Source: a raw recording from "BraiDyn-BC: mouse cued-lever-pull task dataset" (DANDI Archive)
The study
25 water-restricted, head-fixed mice were trained over 15 sessions to pull a lever with the right forelimb within 1 s of a tone and hold it for water, while the dorsal cortex was imaged. The collection was made to relate cortex-wide activity to movement and to behavioural change during learning.

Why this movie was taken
It is one excerpt of many, not chosen for its content: training day 9, awake male VGluT1-Cre::Ai162 mouse, 121 days old. GCaMP6s in excitatory neurons reports population calcium, not single cells, through the intact skull. Left panel: blue-excited fluorescence, fixed contrast. Right panel: blue minus violet dF/F, against each pixel's 25th percentile in the clip, -4.3% (black) to +21.4% (white); some blood-flow signal remains on vessels. Olfactory bulbs at top, visual cortex at bottom, left hemisphere on the left. 199 frames, 0-59.4 s, each averaging 9 raw frames (about 0.3 s), so faster changes are blurred. No spatial scale. Tones: 3.9, 35.7 s (successful pulls), 19.1, 29.5 s (pulls too short). Water: 4.2, 36.2 s. Longer pulling bouts: 4.0-4.9, 6.3-10.0, 12.6-14.3, 29.7-30.8, 36.0-39.3, 43.2-44.5 s; others are brief. Main licking: 4.0-9.2, 12.3-13.6, 19.3-20.7, 29.6-30.6, 35.9-39.7, 43.5-48.7, 52.5-54.6 s.

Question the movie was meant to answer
Does cortical activity change around tones, pulls, licking, water or other movement, and if so where and when?

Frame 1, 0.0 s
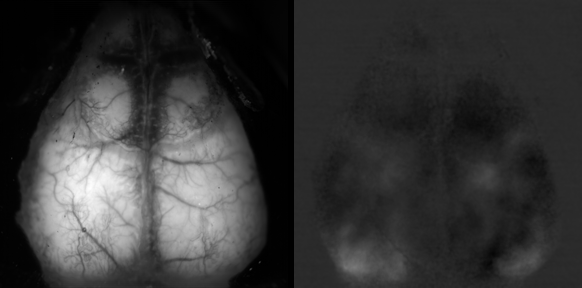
The film shows the dorsal cortex of an awake, water-restricted mouse, seen through the intact skull: frontal motor areas behind the olfactory bulbs, somatosensory cortex behind and lateral to them, and visual cortex at the back. Excitatory neurons carry GCaMP6s. When they fire, calcium enters and the indicator brightens within a few hundred milliseconds, then fades more slowly, so each point reports the summed activity of many cell bodies and their processes. The areas are linked by long-range axons, within a hemisphere and across the callosum, and normally work as partly shared, bilateral networks. The task asks how a tone becomes a right-forelimb pull, which draws mainly on left motor and forelimb somatosensory cortex, and how licking and reward add to this.

Now, nearly four seconds before the first tone and with no long pull or main licking bout under way, the cortex is mostly quiet. Frontal motor cortex sits near or below its reference level, lowest on the right. Visual cortex is moderately active in both hemispheres, more extensively on the left, and a weaker patch lies in right somatosensory cortex, probably its limb or trunk territory, with a fainter counterpart on the left. This is probably spontaneous or visually driven activity; one frame cannot separate them.

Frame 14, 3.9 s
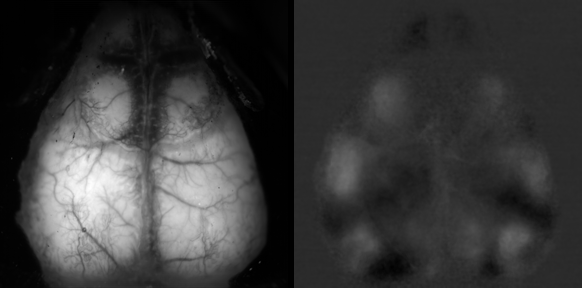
The cortex does not wait quietly for the tone. Well before it, a sequence of roughly mirror-image patterns passes through both hemispheres, each changing within about a second. Broad activity, strongest in medial somatosensory cortex, first spans motor, somatosensory and visual areas at 0.6 s, then fades. By 1.8 s excitatory neurons in frontal and anterolateral motor cortex are strongly active on both sides while visual cortex falls well below its reference. The frontal signal then decays as visual cortex partly recovers.

At tone onset, a weaker frontal focus remains, stronger on the left, and lateral somatosensory cortex, probably whisker or face territory, is active, also more on the left. That left lateral patch was already visible at 3.3 s, so the tone did not start it. Lateral visual areas are raised while more medial visual cortex stays low. No lever pull or lick is recorded before 4.0 s, so the frontal episode probably reflects an unrecorded facial or body movement, arousal or anticipation; residual blood-flow signal may deepen the visual trough.

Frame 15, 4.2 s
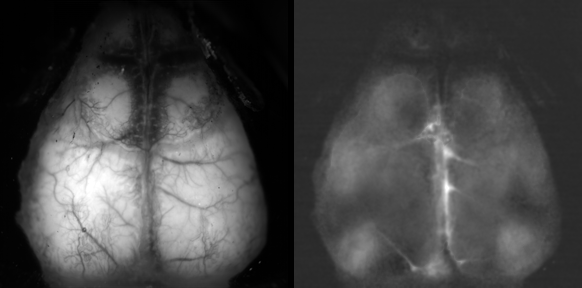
The cortex now shifts from separate patches to a weak, widespread rise in both hemispheres, as pulling and licking have just begun and water arrives. Excitatory activity probably increases across frontal motor, somatosensory and visual areas together, as movement and arousal commonly do in awake mice. The lateral visual patches and the left lateral somatosensory patch, present before the pull, remain the strongest cortical foci, and the earlier dips in medial visual and posterior lateral cortex become shallower. No distinct left forelimb motor focus stands out, and tone, pull, lick and water fall too close together to separate.

The strongest change is vascular, not neuronal: the midline sinus and the veins draining into it light up within one frame. The uncorrected fluorescence over the sinus jumps by almost a fifth, against about 5% in nearby medial cortex, and the correction removes only part of it. Brightening means less light is absorbed there, so the large veins probably lose blood as the effort begins. In running mice the large draining and meningeal veins also show an early fall in haemoglobin (PMC11931294). Part of the diffuse cortical rise may share this cause.

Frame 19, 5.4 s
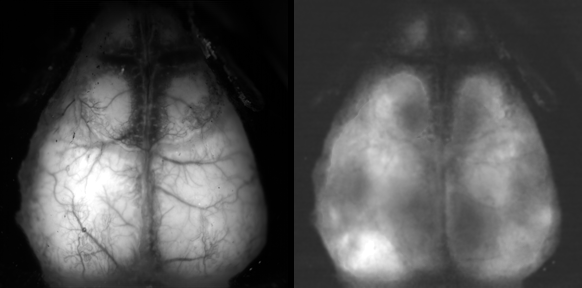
The cortex moves from a weak, diffuse rise to strong, area-specific activity as the pull ends at about 4.9 s and licking continues. Excitatory neurons build activity over about a second in anterolateral frontal motor cortex and in medial somatosensory cortex, probably limb and trunk territory, on both sides. This bilateral pattern fits licking, postural bracing and sensory feedback from the limbs better than a command confined to left forelimb cortex. Medial frontal and medial posterior cortex stay comparatively low, so the activation is not uniform.

Left visual cortex climbs furthest, while the right visual patch stops growing and becomes more diffuse. Changing visual input, gaze or arousal could contribute; the cause is unresolved. The olfactory bulbs also rise, more on the left, perhaps with sniffing.

The sinus and vein signal fades by 5.1 s as the pull finishes, supporting an effort-related vascular or movement effect. Since cortex keeps brightening meanwhile, that effect cannot explain most of its rise.

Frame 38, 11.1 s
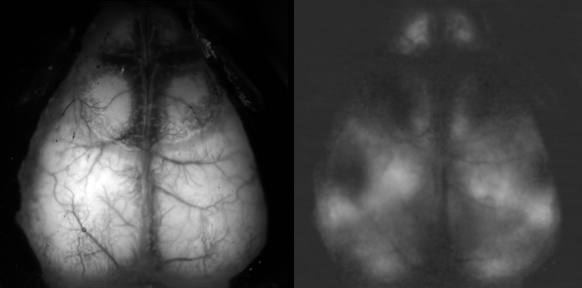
The cortex holds a bilateral movement pattern through the second, untoned pull, then reorganises as movement ends. From 6.3 to 9.3 s, excitatory neurons in anterolateral frontal motor and medial somatosensory cortex stay active on both sides, probably through continuing motor drive and limb and orofacial feedback. Frontal activity starts to fall as licking ends at 9.2 s, while the pull still has most of a second to run, and is at reference by 11.1 s. Licking therefore probably sustained it more than pulling, though the two ends are close. Medial somatosensory cortex instead rises again to about 10 s, perhaps with lever release or postural adjustment, while posterolateral cortex and the olfactory bulbs strengthen, perhaps with whisking and sniffing.

The left visual peak has fallen by about half at 6.3 s, but its medial part stays active through the pull. Right lateral visual cortex drops sharply by 8.4 s, the left more weakly by 9.3 s, and both recover; reduced visual drive or uncorrected blood-volume change could explain this.

The sinus signal returns by 5.7 s, before this pull is recorded, and is almost gone by 9.6 s, before it ends. It had faded earlier during licking alone, so it fits changing effort better than either behaviour by itself.

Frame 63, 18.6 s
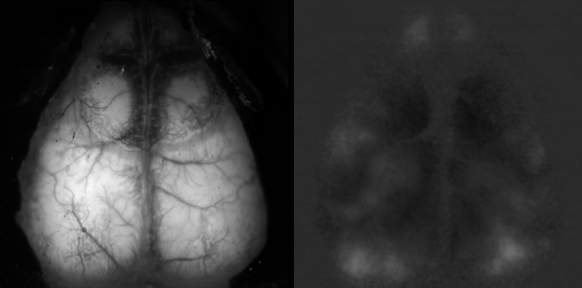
The cortex repeats the earlier movement sequence and then settles before the second tone. By 11.7 s, between pulls, narrow medial frontal strips are active on both sides while lateral frontal cortex is at reference. As licking and the third long pull begin, excitatory activity spreads through frontal motor cortex on both sides. By 13.5 s medial somatosensory cortex is strongly active, slightly more on the left, which fits added feedback from the right forelimb, although the response remains bilateral.

As the pull ends, left posterolateral cortex and the olfactory bulbs rise again, peaking at 14.4 s. Frontal activity falls first, so by 15.0 s these areas stand out. Slow GCaMP6s decay cannot explain a new rise, and whisking or sniffing is a plausible cause, but posterolateral cortex was also strongly active at pull onset, so this is not only a post-movement signal. Nearly all areas then collapse by 16.2 s, with small anterolateral troughs.

Lateral visual cortex recovers on both sides by 17.4 s. A brief rise then crosses lateral and medial somatosensory, anterolateral and bulb areas at 17.7–18.0 s, with weak sinus brightening but no recorded pull or lick, so an unrecorded movement is likely. By 18.6 s frontal cortex has sunk below reference, with no clear motor build-up half a second before the tone.

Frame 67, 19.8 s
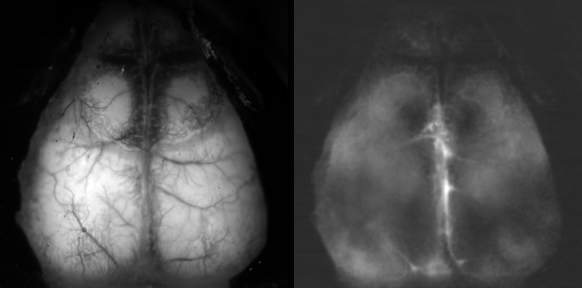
The second tone is followed by the same kind of switch as the first, but this pull is too short and brings no water, so reward is not needed for it. Around the tone at 19.1 s the cortex is still subdued: the olfactory bulbs fade, and left visual cortex falls below reference at 19.2 s while a right visual patch persists.

By 19.5 s, as pulling and licking start, excitatory activity rises on both sides in lateral frontal, anterolateral and medial somatosensory cortex together, and strengthens by 19.8 s. The left anterolateral patch was active before the tone, so only its growth belongs to this response. The strong lateral component suggests orofacial drive and feedback from licking, with a limb contribution from the pull; no left forelimb focus dominates. Medial frontal cortex remains low.

The sinus and its veins brighten faintly at 19.2 s, before most of the cortical rise, and strongly by 19.5 s. Even a brief effort therefore seems enough to disturb venous signal, which may inflate the diffuse rise.

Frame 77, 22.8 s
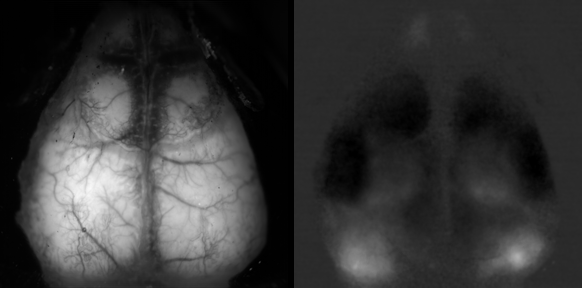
The cortex peaks during pulling and licking, then disengages area by area as licking ends near 20.7 s. Excitatory activity in lateral frontal motor and medial somatosensory cortex is strongest around 20.1–20.4 s. The somatosensory peak is slightly greater on the right, the side of the pulling limb, so it argues against a purely contralateral forelimb response and fits postural or bilateral limb feedback better. Frontal activity drops by 21.3 s. Medial somatosensory activity outlasts it, helped perhaps by another brief pull at 21.2 s, and a small left anterolateral patch, perhaps mouth or face cortex, persists to 22.2 s.

Lateral somatosensory cortex, probably whisker or face territory, falls below reference on both sides from 21.3 s. The posterolateral strip behind it instead rises modestly by 21.9 s with the olfactory bulbs, as after the longer pulls, so the two neighbours separate. Sniffing and whisking remain possible causes. By 22.8 s the lateral and frontal troughs are deep, probably from reduced drive, with delayed blood-volume change possibly adding.

Left visual cortex stays active and the right recovers strongly from 21.9 s, repeating the earlier visual–frontal opposition. The sinus signal fades by 21.9 s, well before visual activity.

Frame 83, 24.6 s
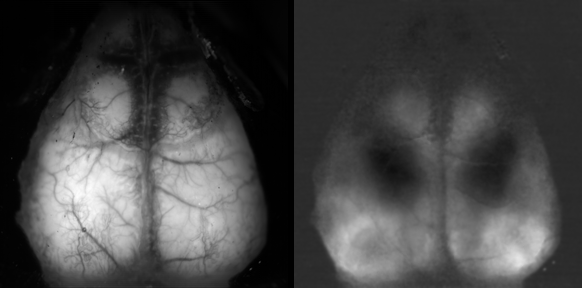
The cortex leaves its post-lick quiet and enters a new bilateral pattern, with no tone, lever pull or lick recorded up to this point. From 22.8 to 23.7 s the frontal troughs fill in and the olfactory bulbs fade, while lateral visual foci persist. The lateral somatosensory troughs first deepen and recover later, earlier on the right. Excitatory activity then rises abruptly: visual cortex peaks on the right at 24.3 s. By 24.6 s activity also spans medial posterior cortex, probably including retrosplenial areas, and medial frontal cortex on both sides.

Medial somatosensory cortex, the limb and trunk territory active during pulls, does not join. It had sunk below reference by 23.4 s, more on the left, and stays there. This is nearly the reverse of the movement pattern, and frontal and visual cortex now rise together, so their earlier opposition is not fixed. Long-range visual–retrosplenial–frontal connections could support a spontaneous or arousal-linked event. The head also shifts very slightly at 24.3–24.6 s, so a postural movement may accompany it; visual input remains possible. The sinus stays dark, unlike during pulls, so an effort-related venous effect is unlikely.

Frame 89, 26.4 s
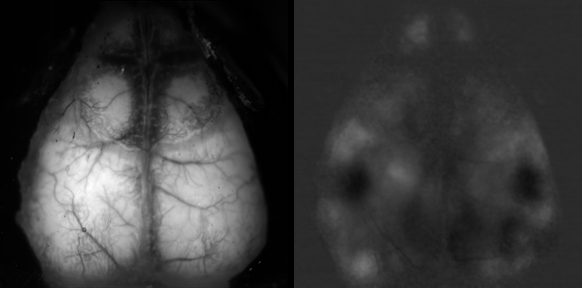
The cortex swaps one bilateral network for another as a brief, untoned pull and an isolated lick are recorded at 25.0 and 25.6 s. The posterior–medial frontal event is short: visual and medial posterior activity fades from 24.9 s, while the medial somatosensory troughs fill within about 0.6 s. Excitatory neurons then become active in lateral frontal and anterolateral cortex, probably mouth and face territory, peaking around 25.8 s, just after the lick, and stronger on the left. The olfactory bulbs and posterolateral strip rise too. Orofacial movement and sniffing could drive this. The sinus brightens faintly from 24.9 to 25.5 s, consistent with the small pull, but darkens before the anterolateral peak has faded.

By 26.4 s frontal activity has largely decayed, leaving a small left medial somatosensory focus, perhaps feedback from the right limb. Lateral somatosensory cortex, probably whisker territory, sinks into focal troughs on both sides while the bulbs and posterolateral strip stay raised, again separating neighbouring areas. Reduced whisker drive or local inhibition could explain these troughs, with blood-volume change possibly contributing.

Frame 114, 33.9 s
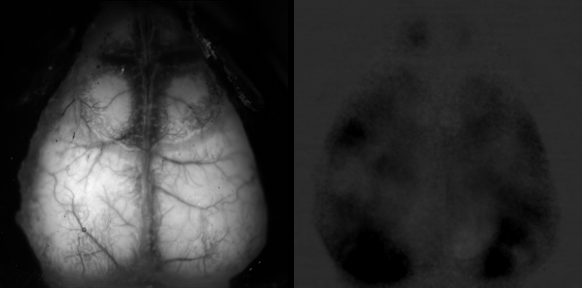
The cortex sinks into quiet before the third tone, switches on with a short, unrewarded pull, then shuts down again. By 27.3 s the lateral somatosensory troughs have spread forward into anterolateral cortex on both sides. By 28.8 s these have filled and the low region has moved to posterior and visual cortex, more on the right. A medial posterior focus, perhaps retrosplenial, grows from 28.2 s, first and more strongly on the left, with a left lateral somatosensory patch, so the tone at 29.5 s meets an already changing cortex.

From 29.7 s, as pulling and licking begin, the sinus brightens strongly and excitatory activity rises in lateral frontal and somatosensory cortex, while lateral visual areas stay low. By 31.5 s, after both behaviours end, activity spans most of the cortex and the bulbs, but the sinus is dark. This broad phase is therefore unlikely to be venous; sensory feedback, whisking or sniffing, or arousal after the missed reward could sustain it.

By 32.7 s activity has retreated to midline and visual areas, strongest in right lateral visual cortex. By 33.9 s visual cortex is deeply low on both sides, with frontal cortex also low, so the two are not simply opposed.

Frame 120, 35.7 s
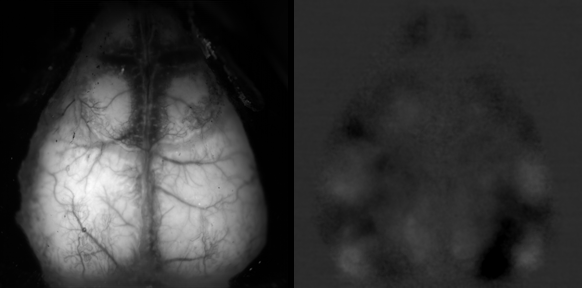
The visual cortex begins to recover from its trough before the fourth tone, but piece by piece, with no long pull or main licking bout under way. Small lateral visual foci emerge by 34.5 s and peak on both sides at 34.8 s, then weaken. A strip of left medial posterior cortex, perhaps medial visual or retrosplenial, is strongest around 35.1–35.4 s. Between these flanks the left trough becomes shallow, whereas the right stays deep, so parts of the visual system recover separately. A gaze shift or spontaneous drive to a subset of visual areas could explain this; lingering blood-volume change may deepen the right trough.

Lateral somatosensory cortex also builds on the left from about 34.5 s and on the right slightly later, perhaps with whisker or face movement. The frontal cortex gains only a faint left patch, and the sinus stays dark. As at the first successful tone, lateral sensory patches are already active at tone onset, without strong motor build-up, so the tone did not start them.

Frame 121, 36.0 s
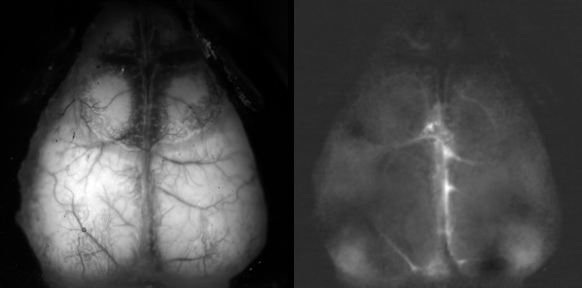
The cortex enters its second rewarded pull much as it did the first: within one frame of pulling and licking starting, a weak, diffuse rise spreads across both hemispheres. Excitatory neurons probably contribute through movement and arousal, but no left forelimb motor focus emerges. The lateral visual patches, present before the tone, remain the strongest cortical foci, the left lateral somatosensory patch broadens into its surroundings, and the left anterolateral and right visual troughs become much shallower.

The dominant change is again venous: the sinus and the mouths of its draining veins brighten abruptly, while a short posterior stretch stays dark. As at the first pull, uncorrected fluorescence over the sinus rises by almost a fifth, which points to less absorbing blood there rather than to neuronal firing or raised venous volume. The image itself hardly moves, so sideways brain shift is an unlikely cause. The same disturbance may lift the whole cortex and partly fill the troughs. Water arrives at about 36.2 s, too close to this frame to isolate a reward response.

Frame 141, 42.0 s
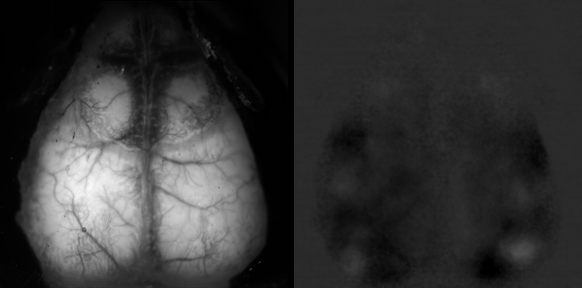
The cortex repeats the movement pattern of the first rewarded pull, then shuts down once pulling and licking end. By 36.9 s excitatory neurons are active on both sides in lateral frontal motor and medial somatosensory cortex, and stay so through the pull, while medial frontal and medial posterior cortex remain low. The somatosensory focus is at least as strong on the right, so again sustained bilateral limb, postural and orofacial feedback fits better than a left-only forelimb command.

Both visual cortices rise at pull onset, but the lead switches sides: the right peaks at 36.6–36.9 s and decays, while a more medial left focus overtakes it by 37.5 s and still dominates at 39.3 s. A gaze shift could do this, but eye position is unknown.

The sinus dims at 37.5 s, well before the pull ends, partly recovers by 38.4–39.0 s and has gone by 39.9 s, when the cortex is still active, so venous signal cannot explain that activity. The bulbs and right posterolateral cortex are then raised, perhaps with sniffing and whisking. By 41.1 s only lateral, visual and bulb patches persist; by 42.0 s anterolateral and posterior troughs appear, with right lateral visual cortex still active.

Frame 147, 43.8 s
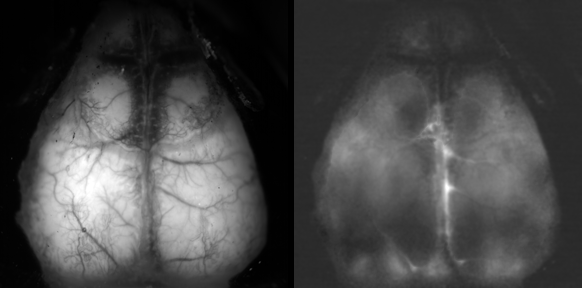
The cortex moves from a visual episode into a self-initiated pull. With no tone or water here, the movement pattern needs neither. Before the pull, excitatory activity refills the visual troughs: lateral foci grow on both sides by 42.6 s, and the right one spreads medially by 42.9 s, then largely fades by 43.2 s. Medial somatosensory cortex stays below reference meanwhile, lowest on the left.

Lateral somatosensory cortex builds from 42.3 s, first and more strongly on the left, while a faint bilateral frontal rise has faded by 42.9 s. Lateral sensory activity thus again precedes movement without an obvious motor build-up, perhaps through whisking or facial preparation.

Once pulling and licking begin, the sinus and its veins brighten by 43.5 s, with the bulbs and a diffuse cortical rise that they may inflate. By 43.8 s lateral frontal and medial somatosensory cortex strengthen on both sides while medial posterior cortex stays low, so area-specific neuronal drive is probably emerging beneath the venous disturbance, still without a dominant left forelimb focus.

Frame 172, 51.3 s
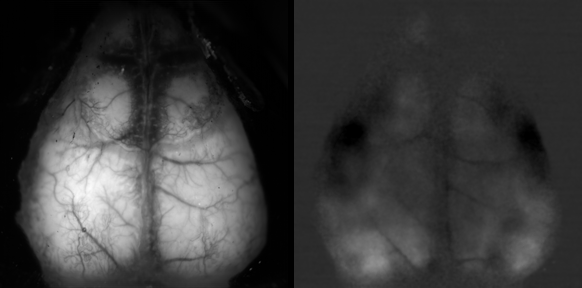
The cortex sustains its movement pattern after the long pull ends at 44.5 s, then switches to a sensory-visual state and shuts down. Until 46.1 s licking continues without a recorded pull, yet excitatory neurons stay active on both sides in medial somatosensory cortex and roughly double their signal in lateral frontal cortex. Orofacial drive and postural feedback can therefore maintain the pattern; shorter pulls at 46.1–46.8 and 48.1 s may then add to it. Lateral visual cortex meanwhile sinks into paired troughs, deepest around 46.5–47.1 s, perhaps from reduced visual drive or a blood-volume change.

The sinus nearly fades by 45.0 s, flares with the 46.1 s pull, darkens by 47.1 s and brightens again around the 48.1 s pull, while licking runs throughout. It therefore follows brief efforts better than licking itself.

As licking stops at 48.7 s, anterolateral and lateral somatosensory cortex surge, mostly on the left, with the sinus dark. By 50.1 s activity is broad: both visual areas, right posterolateral cortex and a left lateral somatosensory focus are strongest, perhaps with whisking or changed arousal. By 51.3 s most areas have collapsed, with deep anterolateral troughs on both sides, probably in mouth or face territory, while visual cortex remains moderately active.

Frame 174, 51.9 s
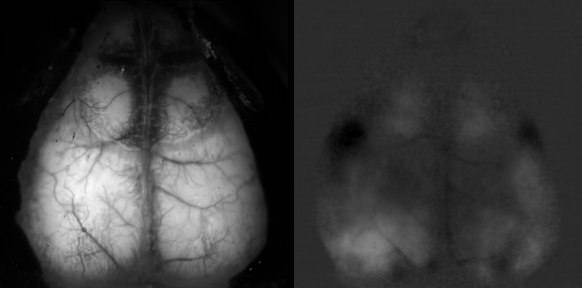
The cortex stays in its post-lick quiet, but activity is redistributed area by area about half a second before the next main licking bout. Frontal motor cortex holds a weak, bilateral signal that becomes slightly more focal by 51.6 s and persists, while medial somatosensory cortex sinks toward or below its reference, more clearly on the left. This faint frontal signal could be early preparation for licking, but it was already present at 51.3 s and similar frontal episodes have come without licking, so it is no clear lick signal.

The right anterolateral trough shrinks while the left stays deep, and a right lateral somatosensory strip strengthens behind it by 51.9 s, perhaps with whisker or face movement. Visual activity becomes lopsided: the right lateral focus fades, whereas the left dips at 51.6 s and then recovers. Changed gaze or spontaneous drive could explain this. The bulbs fade and the sinus stays dark, giving no sign of a new effort.

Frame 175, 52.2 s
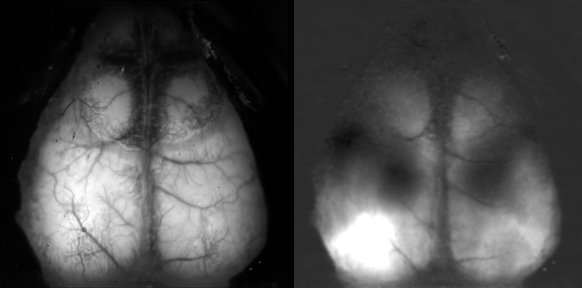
The cortex breaks abruptly out of its post-lick quiet into the visual–retrosplenial–frontal pattern seen at 24.6 s, just before main licking resumes and with no tone or lever pull. Within one frame, excitatory neurons in left visual cortex become so active that the signal exceeds the display range, so its true peak is unknown. Right visual cortex rises more modestly, and medial posterior, medial frontal and posterolateral cortex strengthen on both sides.

Medial somatosensory cortex, probably limb and trunk territory, does not join: it stays near or below reference, most deeply on the left. The right anterolateral trough has largely filled; the left is shallower but persists.

At 24.6 s the visual peak was on the right, so this shared pattern can be led by either hemisphere. The head again shifts very slightly, in the same direction as then, so an unrecorded postural movement probably accompanies the event; the shift is far too small to create the signal. Right-eye input, a gaze shift or arousal could drive the visual lead. The sinus stays darker than the adjacent cortex, making a pull-like venous effect unlikely. The visual lead does not suggest a primarily lick-motor signal, although preparation may contribute frontally.

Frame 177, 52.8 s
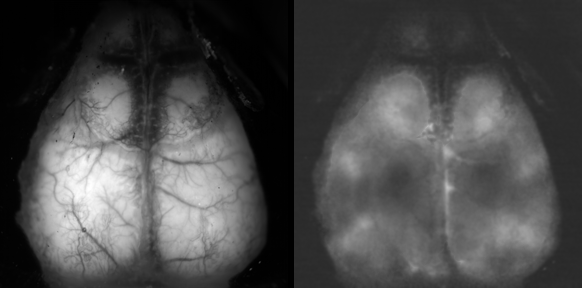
The cortex swaps its visual-led state for a frontal and lateral orofacial pattern as main licking begins at 52.5 s, with no tone or water; an untoned pull follows at 52.8 s. Left visual activity falls by at least a third within one frame and by 52.8 s shrinks to a lateral strip, with a separate lateral focus on the right. That fall is fast for GCaMP6s, so blood-volume or movement error may exaggerate it. Meanwhile frontal motor cortex, medial as well as lateral, rises on both sides, the left anterolateral trough fills, and paired lateral foci sharpen by 52.8 s, fitting licking drive and mouth, face or whisker feedback.

Medial somatosensory cortex stays among the lowest territories, although its troughs become shallower. Licking can thus begin without strong activation there, supporting a limb or trunk contribution during pulls, though a delayed rise remains possible.

The sinus brightens from 52.5 s, as at pull onset. The start of the pull, or bracing for it, probably empties the large veins again and may inflate the diffuse rise, but hardly the paired foci.

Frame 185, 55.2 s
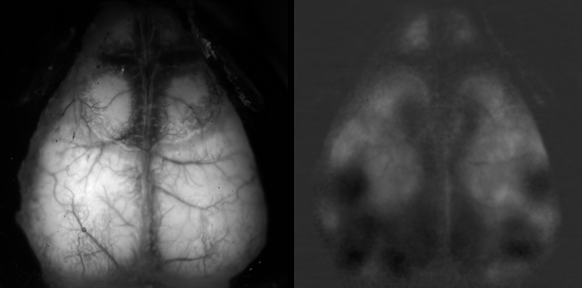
The cortex now completes its movement pattern: the delayed medial somatosensory rise, left open in the last note, arrives within a second of the lever pull recorded at 52.8–53.8 s. These limb and trunk territories return to near their surroundings by 53.1 s and are active on both sides by 53.7 s, while medial frontal and medial posterior cortex sink. Licking had begun before the rise and the pull coincides with it, so limb feedback fits better than licking alone. The sinus is strongest at 53.1–53.7 s, also during the pull.

A lateral somatosensory territory, probably whisker cortex, drops into paired troughs from 53.7 s, deeper on the left, while the anterolateral patches just ahead of them stay active. Reduced whisker drive or local inhibition may separate these neighbours. Right lateral visual cortex peaks at 53.1 s, then fades; by 54.9 s troughs occupy both visual areas, perhaps with a blood-volume contribution.

After licking ends at 54.6 s, lateral frontal and medial somatosensory activity persists, weakening by 55.2 s, and the bulbs strengthen, perhaps with sniffing. The sinus has nearly faded, so venous signal cannot sustain this activity.

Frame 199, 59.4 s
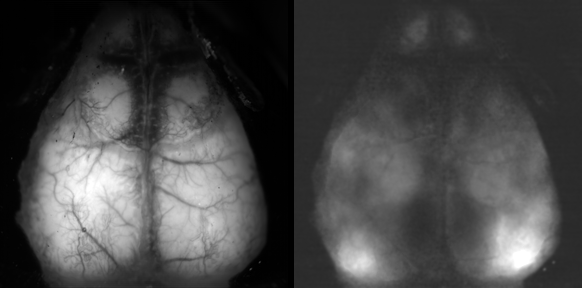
The cortex shuts down after licking, rebuilds in sensory areas, and ends the film in a movement-like state joined by strong visual activity, after a brief, untoned pull at 58.5–58.7 s with isolated licks at 58.6 and 59.3 s. Frontal and somatosensory activity collapses by 55.8 s as troughs spread through lateral, posterolateral and visual cortex, deepest in right visual cortex. By 56.7 s lateral visual foci emerge on both sides. Lateral somatosensory cortex, probably whisker territory, then switches from trough to active patch, on the left by 57.3 s and on both sides by 57.9 s, perhaps with whisking, while the posterolateral strip behind it and frontal areas stay quiet.

At 58.5 s the sinus brightens with the pull, and by 58.8 s medial somatosensory cortex has risen on both sides, fitting limb feedback or bracing. Right visual cortex then surges to the top of the display range by 59.4 s, when the sinus has faded, so venous signal cannot explain it; arousal or changed visual input could. Unlike at 24.6 and 52.2 s, medial posterior cortex stays comparatively low while medial somatosensory cortex is active, so strong visual activity can accompany either pattern.

